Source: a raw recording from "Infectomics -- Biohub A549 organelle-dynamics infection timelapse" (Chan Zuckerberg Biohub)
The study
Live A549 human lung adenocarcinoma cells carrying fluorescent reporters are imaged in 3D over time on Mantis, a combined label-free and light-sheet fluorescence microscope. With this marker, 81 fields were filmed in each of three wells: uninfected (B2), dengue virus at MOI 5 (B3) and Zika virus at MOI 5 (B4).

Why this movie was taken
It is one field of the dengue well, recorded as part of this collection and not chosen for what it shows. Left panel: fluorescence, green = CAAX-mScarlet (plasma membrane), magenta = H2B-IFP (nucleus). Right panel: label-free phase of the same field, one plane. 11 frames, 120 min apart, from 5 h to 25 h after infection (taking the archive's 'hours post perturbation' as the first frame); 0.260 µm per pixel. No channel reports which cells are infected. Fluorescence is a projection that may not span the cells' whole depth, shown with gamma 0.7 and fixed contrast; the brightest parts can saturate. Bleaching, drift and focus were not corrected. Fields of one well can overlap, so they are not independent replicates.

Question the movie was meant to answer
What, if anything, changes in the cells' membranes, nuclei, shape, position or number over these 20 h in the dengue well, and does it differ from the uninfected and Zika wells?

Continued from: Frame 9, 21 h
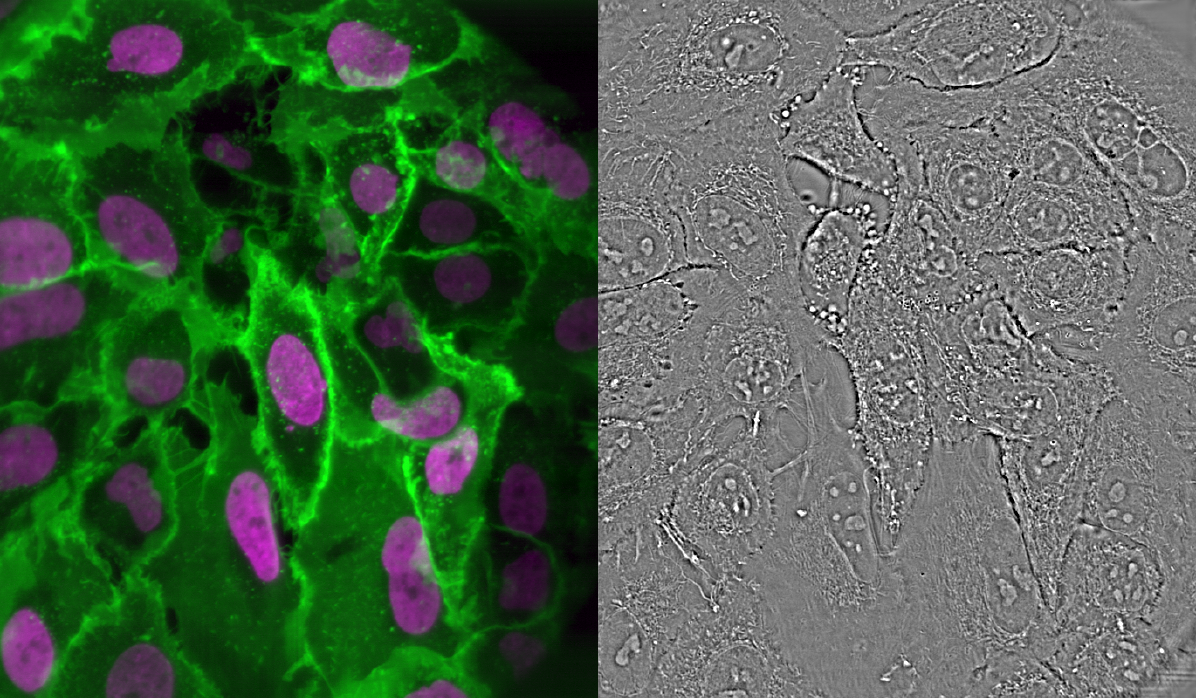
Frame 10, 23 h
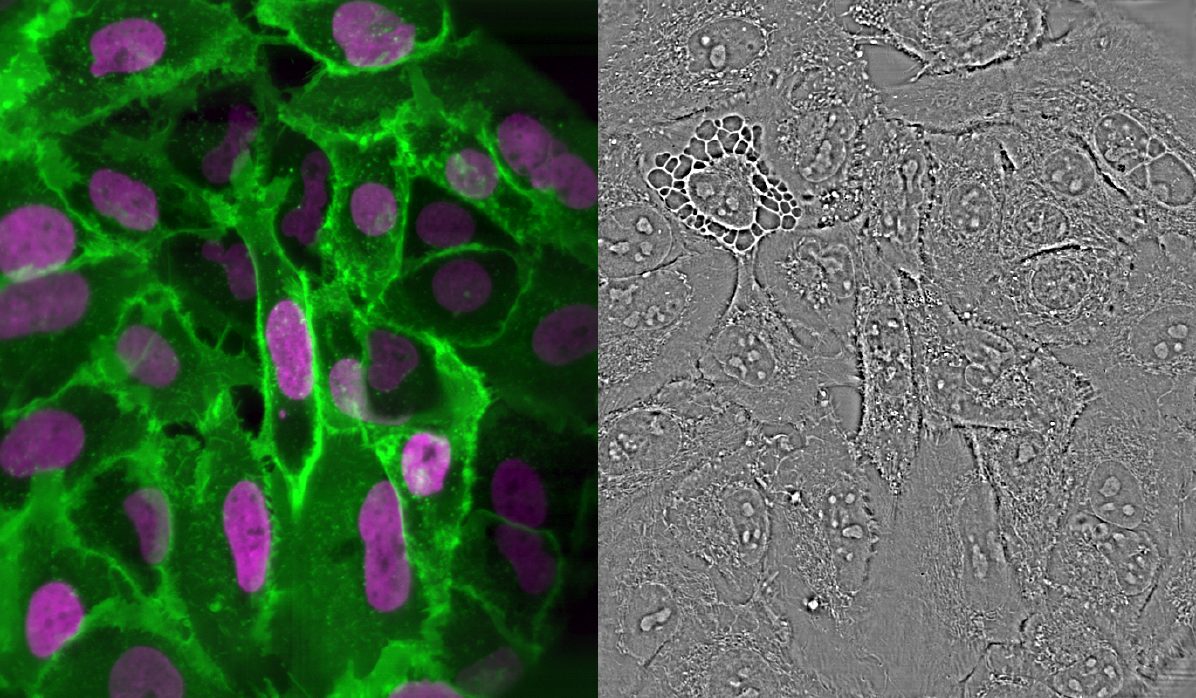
One cell bordering the recently divided group has undergone rapid cytoplasmic vacuolation: in phase, a foam of tightly packed compartments, roughly 2-5 µm each, surrounds its nucleus where only granular cytoplasm lay at 21 h. CAAX-mScarlet does not outline them, so swollen ER or endolysosomes are more likely than fresh plasma-membrane vesicles, though neither is labelled. Its nucleus is indented and about a third smaller in projected area, as if squeezed by the swelling, but H2B remains uncondensed. Extensive ER-derived vacuoles, leading to paraptosis-like death, are reported in Zika-infected cells (PMC6971992), so this is the first candidate viral effect here; general stress could do the same, and one unmarked cell cannot link it to dengue.

Next to it, the small, dim nuclei have enlarged and their cells have spread, losing their beaded edges. This favours recovery after division over the early damage considered at 21 h; the lobed nuclei may reflect faulty segregation.

The micronucleated cell has sent a forked protrusion between them, its nucleus following by about 8 µm, confirming reversed polarity.

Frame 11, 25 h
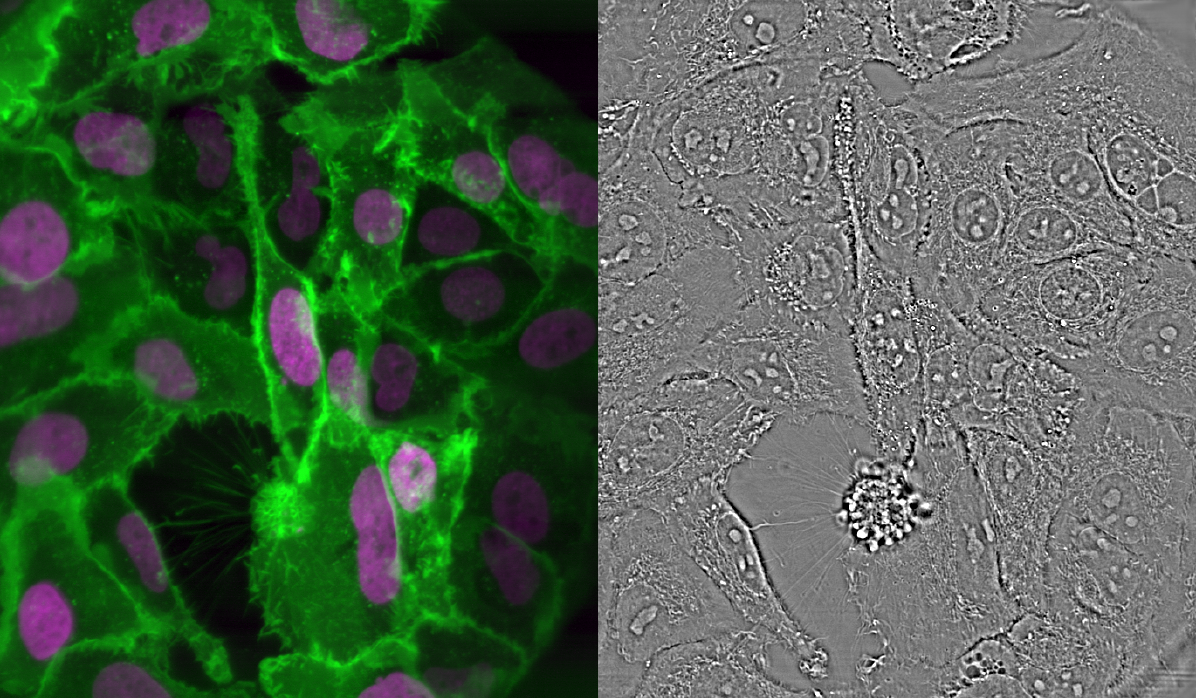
The bright, elongated nucleus of one spread cell has disappeared, and the cell has probably died by apoptosis: where it lay at 23 h, bare substrate is crossed by CAAX-lined retraction fibres converging on a body about 20 µm wide, covered in blebs. Actomyosin contraction and blebbing would produce this. Only small H2B specks remain there; an overlapping field of the same well shows a few small, rounded H2B pieces beside the same body, supporting chromatin fragmentation, though most of the nucleus may lie above the projected depth. Mitotic rounding also leaves such fibres, but the extensive blebbing and absence of chromosomes favour death. Dengue is possible but unproven.

The vacuolated cell has lost its foam and its nucleus has moved about 15 µm, regaining most of its area and still uncondensed. The overlapping field shows the same loss, so the swelling was probably reversible, unlike the lethal vacuolation described for Zika. A smaller cluster of vacuoles has appeared in a cell at the field's edge, so vacuolation is not confined to one cell. The micronucleated cell's forked front has narrowed into a strip while its nucleus has barely advanced. Its neighbours remain adherent; one death-like event needs comparison across wells.

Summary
A549 cells in this subconfluent sheet crawl with actin-driven fronts, stay partly attached to neighbours and deform their nuclei as they squeeze past. From 5 to 17 h the cells mainly rearranged: they closed gaps as others opened, and fronts ruffled, flattened and withdrew. Nuclear notches came and went, supporting mechanical deformation. The micronucleated cell migrated until about 17 h, its nucleus covering up to 24 µm in 2 h, then withdrew its front at 19 h and reversed polarity by 21-23 h.

The first clear mitosis came at 19 h, and by 21 h it and one neighbouring cell had probably divided. Other small nuclei that appeared beside them more likely belonged to rounded cells spreading down from above the projected depth. At 23 h one cell's cytoplasm filled with vacuoles and its nucleus shrank by about a third in area; both had largely recovered at 25 h. At 25 h a spread cell had collapsed into a blebbed body trailing retraction fibres, probably by apoptosis. Most cells remained adherent, with uncondensed chromatin. Dengue replication may have been proceeding unseen.

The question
Partly answered. Membranes, shapes, positions and nuclei changed throughout, mostly through migration and crowding (5-17 h). Visible nuclei rose from roughly 20 to 28, through probable divisions (19-21 h), rounded cells settling and traffic across the field edge, so this is not a proliferation rate. There was no widespread cell loss or syncytium formation by 25 h. That fits other work: A549 cells given dengue virus 2 at the same MOI were all infected at 28 h yet looked no different from mock-infected cells (PMC3966871), so normal shape here does not mean uninfected cells. The vacuolation (23 h) and the death-like collapse (25 h) are candidate viral effects in a few cells of unknown status.

Whether the wells differ is not settled. Two uninfected fields also show crawling, ruffling, lobed nuclei, micronuclei, division and a refractile body over a cell, so none of these is specific to dengue. No comparable foam or collapse was seen in them. The one Zika field examined contained several blebbed bodies with H2B fragments from 17 h, more than here. An overlapping dengue field repeats the foam and collapse, but in the same cells, so it adds no independent case. Counts over many fields are needed, with wells replicated.

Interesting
1. From 7 to 11 h the micronucleus passed from behind its nucleus to ahead of it. Between 15 and 17 h it advanced about 18 µm while the nucleus moved 3 µm, then returned 15 µm as the front withdrew. Cytoplasmic flow or motor transport could carry it. Separation is fairly certain; the mechanism is a guess. Faster 3D imaging with microtubule or myosin inhibitors would test it.

2. Two probable divisions lay close together at 19-21 h, and each seems to have left a pair of lobed nuclei, still lobed at 25 h. This could reflect related cells cycling together and faulty segregation, although both mother nuclei were already notched. Confidence is moderate for division, low for segregation errors. Lineage tracking at 5-10 min intervals, with lamin and centromere markers, would test both.

3. The vacuolation at 23 h was probably reversible, suggesting transient ER or endolysosomal swelling rather than committed death. Confidence is moderate: a second, overlapping acquisition shows the foam come and go, which makes a focus shift unlikely, and the nucleus kept similar H2B content. Phase stacks with ER and LAMP1 reporters, followed by dengue NS3 or dsRNA staining of the same cells, would test organelle identity and any link to infection.

